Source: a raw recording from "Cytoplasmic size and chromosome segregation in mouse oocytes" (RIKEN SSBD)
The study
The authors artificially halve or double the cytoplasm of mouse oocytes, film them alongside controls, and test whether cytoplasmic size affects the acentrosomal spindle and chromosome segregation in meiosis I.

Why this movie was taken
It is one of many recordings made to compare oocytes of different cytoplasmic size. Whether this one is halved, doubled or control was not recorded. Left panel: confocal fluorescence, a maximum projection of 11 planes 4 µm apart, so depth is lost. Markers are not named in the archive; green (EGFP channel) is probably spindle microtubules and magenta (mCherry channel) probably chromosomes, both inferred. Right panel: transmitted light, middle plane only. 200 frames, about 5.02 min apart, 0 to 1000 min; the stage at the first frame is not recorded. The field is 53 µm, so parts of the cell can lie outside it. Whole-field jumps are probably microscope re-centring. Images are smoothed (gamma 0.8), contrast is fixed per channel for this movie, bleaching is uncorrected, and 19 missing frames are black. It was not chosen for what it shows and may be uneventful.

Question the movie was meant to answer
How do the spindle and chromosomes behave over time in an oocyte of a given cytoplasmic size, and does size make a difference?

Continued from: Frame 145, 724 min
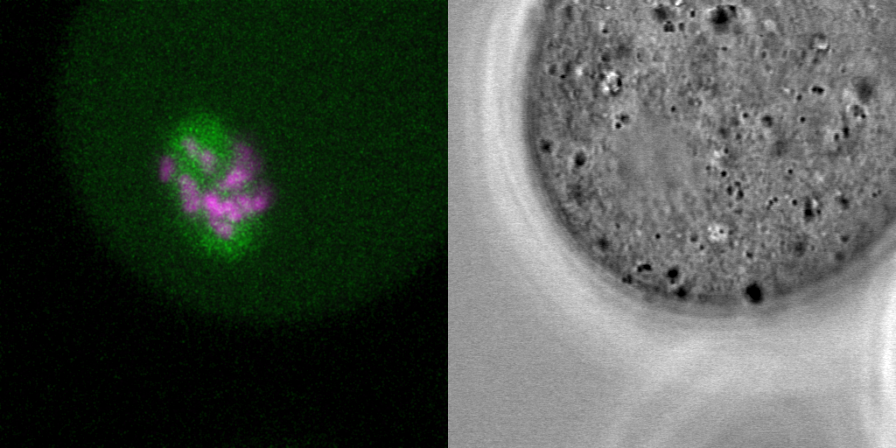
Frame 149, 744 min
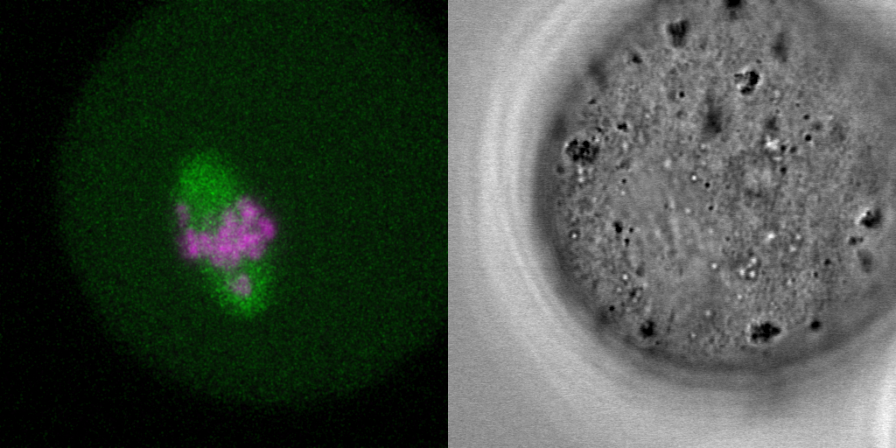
The egg is gathering its meiosis II chromosomes onto a metaphase-like plate, with at least one still misaligned. Chromosomes spread over about 11-12 µm of the spindle axis at 724-729 min form a band roughly 7-9 µm thick by 734-744 min, leaving both ends microtubule-rich. Kinetochore pulling and chromokinesin pushing probably drive this congression. The spindle also appears longer, about 20 µm versus 17 µm, and the granules shift, so turning toward side-on explains part of the narrowing.

One chromosome body lies about 6 µm from the plate, within the half-spindle nearer the cortex, at both 734 and 744 min. It may lack attachment to the far pole, or lie above or below the spindle. Transmitted light at 744 min shows streaks along the axis, consistent with chromosomes or fibres under bipolar tension.

Sister chromatids have not segregated, so metaphase II is approaching rather than complete. The spindle's projected gap from the cortex widens to about 9 µm by 729-744 min, so nothing here indicates movement toward the cortex; rolling probably accounts for the change.

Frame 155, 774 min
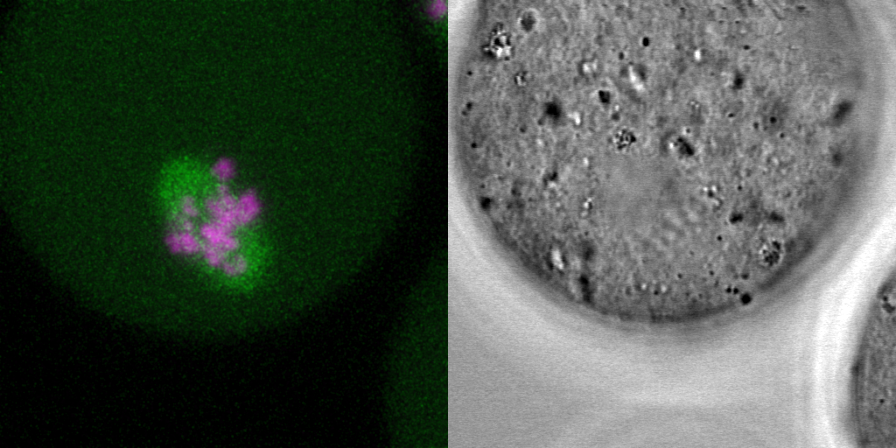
The egg has a metaphase-like meiosis II plate but is not keeping every chromosome on it. At 754 min most chromosomes form a compact band about 5-6 µm thick across the spindle, tighter than at 744 min. The straggler in the half-spindle nearer the cortex stays roughly 6 µm from the band's centre through 769 min, and a body remains there at 774 min, so it probably lacks stable attachment to both poles. From 764 min a second chromosome emerges at the spindle margin, standing clear by 769-774 min.

By 774 min the chromosomes spread more widely along the axis. The spindle keeps most of its length, about 18-20 µm, but swings while the granules move, so tilt could exaggerate what may be real loss of alignment. Transmitted light then shows parallel streaks side by side, consistent with many dyads or fibres under bipolar tension.

Anaphase II has not begun. The spindle's nearer end appears about 9 µm from the cortex at 754-759 min and about 4-5 µm by 774 min, a swing as large and fast as earlier ones and probably due to rolling. A chromosome mass just outside the egg may belong to the polar body or a neighbour.

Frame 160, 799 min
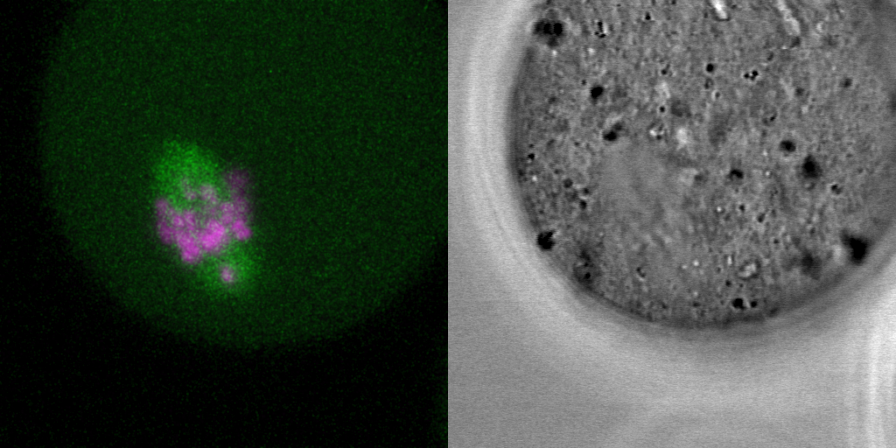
The egg is still holding a bipolar meiosis II spindle without completing its plate. The second chromosome, which stood clear at 774 min, lies back against the edge of the main group by 784-789 min. This could be congression, but it is dim by 794-799 min, so it may instead have moved deeper or behind the others.

The straggler in the half-spindle nearer the cortex stays about 6-7 µm from the group's centre. A body has been seen there since 734 min, so roughly an hour without congression suggests a stable faulty attachment, perhaps of both sister kinetochores to the same pole, or none.

The remaining chromosomes form a brighter arc and a dimmer one with microtubules between them, about 8-9 µm deep along the axis. This looks like a tilted ring, so some of the spreading reported at 774 min was probably tilt as the cell rolled. Spindle length stays near 20 µm and its end about 6 µm from the cortex. Anaphase II has not begun, as expected of an unfertilized egg, aligned or not.

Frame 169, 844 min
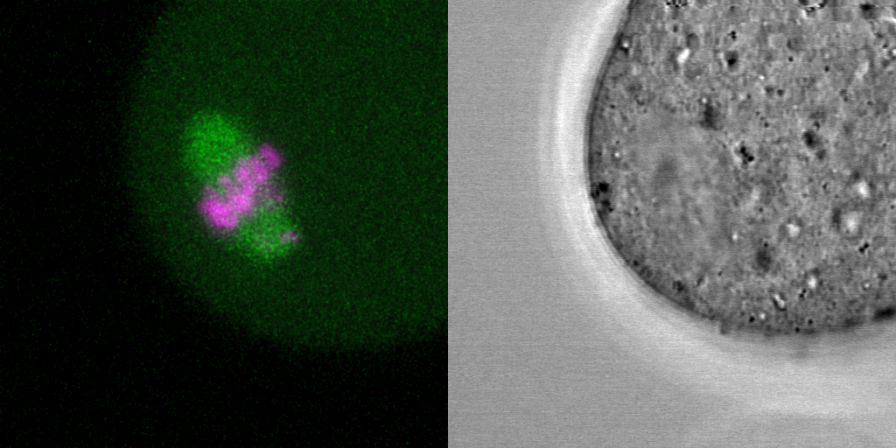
The egg has gathered most meiosis II chromosomes into a tight metaphase plate, but alignment is still incomplete. At 809-814 min a second chromosome again stands off the group, about 6-7 µm away, and is back near its edge by 819 min. At 824-829 min the foreshortened spindle shows discrete bodies spread widely across it. By 834 min it is side-on, with a dense band about 12 µm wide and 4-5 µm thick that persists at 844 min. The granules also change between these views, so rolling probably reveals a plate that already existed. Much of the chromosome spreading seen since 774 min was therefore probably tilt, not loss of alignment.

One small chromosome body lies near a spindle end, about 8 µm from the plate, at 834-844 min, with a fainter spot beside it. It is probably the straggler seen since 734 min, which stayed in the same half-spindle until 819 min and was lost only in the foreshortened views of 824-829 min. Its position near one pole favours attachment to that pole alone, or none.

The spindle remains about 20 µm long and lies roughly parallel to the cortex, 5-7 µm away. Anaphase II has not begun, consistent with Emi2-dependent arrest, so an error could persist there without segregating.

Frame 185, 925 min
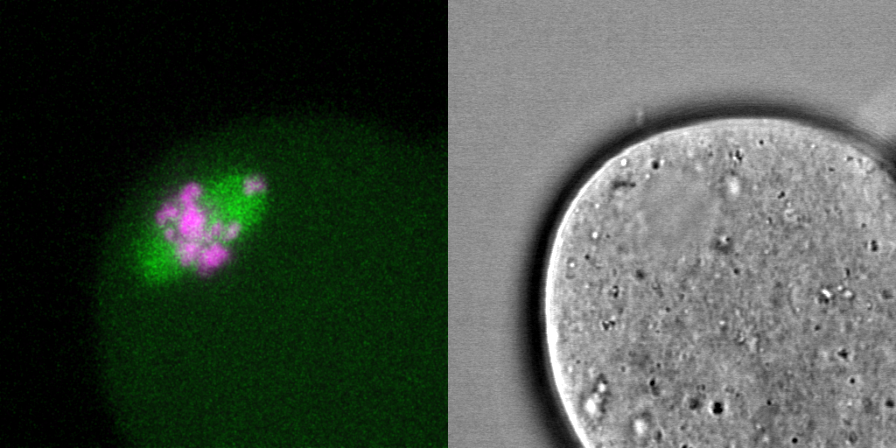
The egg keeps a bipolar meiosis II spindle with one chromosome still close to a pole, so it is arrested without completing alignment. The straggler remains near the same end to 859 min. The spindle then foreshortens at 869-884 min, when no straggler can be told apart, and turns back toward side-on from 889 min with a body about 7 µm off near one end. At 925 min a body lies about 9 µm from the main group's centre. It is probably the straggler seen at 844 min, still held by one pole or unattached, although the rolling does not prove it is the same one or at the same end.

A second body stands off the group on the straggler's side from 899 to 920 min, 6-7 µm away when clearest, and lies near the group's edge by 925 min, so it probably re-congresses, although a change of view could contribute. The spindle, 17-18 µm long, is probably tilted, so the broader main group need not mean that the plate has loosened.

Sister chromatids have not segregated, consistent with Emi2-dependent arrest. The spindle comes closer to the cortex: its projected gap falls from about 7-8 µm at 849-859 min to 2-5 µm from 869 min on. That fits the cortical anchoring typical of metaphase II, but rolling could also bring an already near spindle into profile.

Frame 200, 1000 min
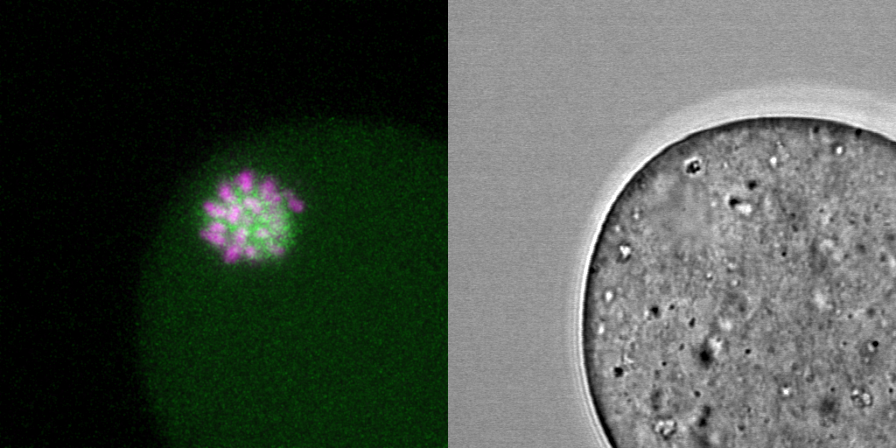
The egg is still arrested in meiosis II with a chromosome off the plate, about 8 h after anaphase I onset. The spindle is nearly side-on at 935 min, with a body about 8 µm from the main group near one end. A body remains 7-9 µm away toward the same side in every available frame to 995 min, through the turns at 950-995 min, so this is very probably one persistent straggler, attached to one pole or to none. From 965 min it often lies outside the main microtubule mass, which favours poor attachment.

By 1000 min the spindle is nearly end-on. About 20 bodies form a rosette 11-12 µm wide, the outer ones radial, with microtubules between them. The straggler lies at the rosette's margin, so it probably sits beside the spindle rather than on its central axis; its nearness in this view is not proof of congression.

No anaphase II occurs, consistent with Emi2-dependent arrest, and the spindle stays about 2-4 µm from the cortex in projection. Incomplete alignment recurred in both divisions, yet anaphase I left no visible laggard. Whether small cytoplasm contributed cannot be judged without confirmed volume and matched controls.

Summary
The mouse oocyte builds spindles without centrioles, probably by MTOCs and chromosome-driven nucleation, and divides asymmetrically. Its nucleus breaks down between 10 and 15 min. As microtubules gather, the chromosomes shift from about 1 to 11 µm off the cell's centre (40-75 min). The microtubule ball elongates into a broad-ended spindle by about 156 min, probably through motor sorting. A first plate-like band appears at 206-211 min and a clear plate at 342-447 min, always with outliers. The spindle turns a pole toward the cortex and comes within roughly 2-4 µm of it (467-487 min). Homologues begin separating between 492 and 503 min, presumably after APC/C activates separase, and stand about 28 µm apart by 528-533 min as a polar body is extruded.

No nucleus re-forms. The egg's chromosomes ring new microtubules by 578-593 min, and an elongated meiosis II spindle appears by 613 min. It is clearly bipolar by 724 min and carries a tight plate at 834-844 min, with one body near a pole. Sister chromatids have not separated by 1000 min, consistent with Emi2-dependent metaphase II arrest. Cell rolling explains many apparent shape changes.

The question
Partly: the movie shows the spindle and chromosome behaviour well, but not the effect of size. The spindle became bipolar early and held about 21-23 µm at metaphase I, while congression took hours and left a chromosome toward one pole at 487 min, 10 min before probable anaphase onset. Anaphase followed roughly 8 h after nuclear breakdown, with no visible laggard (503-533 min), though this does not prove correct segregation. Meiosis II alignment also remained incomplete (734-1000 min). The outline is 53 µm across before division and about 50-51 µm after. Two other single-nucleus recordings fit about 57-62 µm, from partial, deformed outlines, and one with two nuclei about 73 µm, so this is a small oocyte and may be a halved one. Those two smaller recordings have metaphase I spindles of about 20-25 µm, overlapping this one. Their treatments are also unrecorded, so neither spindle length, timing nor misalignment can be attributed to cytoplasmic size.

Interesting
1. A chromosome lies off the plate before each arrest or division: near one meiosis I pole from 457 to 487 min, just before anaphase, and near one meiosis II pole in most views from 734 min. The first fits a checkpoint that tolerates a few misaligned bivalents (PMC3898714); the second could be a dyad attached to one pole, or a single chromatid from an earlier error. Confidence is high for misalignment, moderate for identity, and low for any link between the two. Kinetochore labelling, faster 3D tracking and chromosome counts would test this.

2. The polar body is 22-25 µm wide, about 7-10% of the oocyte's volume if spherical, although the spindle was near the cortex before anaphase. In other mouse oocytes, spindle movement after anaphase onset also sets polar-body size (PMC6168559). One larger oocyte in this set makes a body of about 22 µm, so a large polar body may not depend on a small oocyte. Confidence is moderate for size, low for cause. Measuring volumes and spindle-cortex distance in 3D, with actin perturbation, would test it.

3. Around 613 min, the polar body's chromosomes loosen around a rounded microtubule mass, so it may have inherited enough Cdk1 activity and tubulin to attempt a spindle. A neighbouring small body, probably another polar body, carries a chromosome mass flanked by microtubules at 508-523 min, and a similar body in another recording holds a bipolar spindle. Confidence is moderate that such bodies can build spindles, low for this one, which is out of focus and soon leaves view. Imaging polar bodies with a Cdk1 sensor, across sizes, would test this.

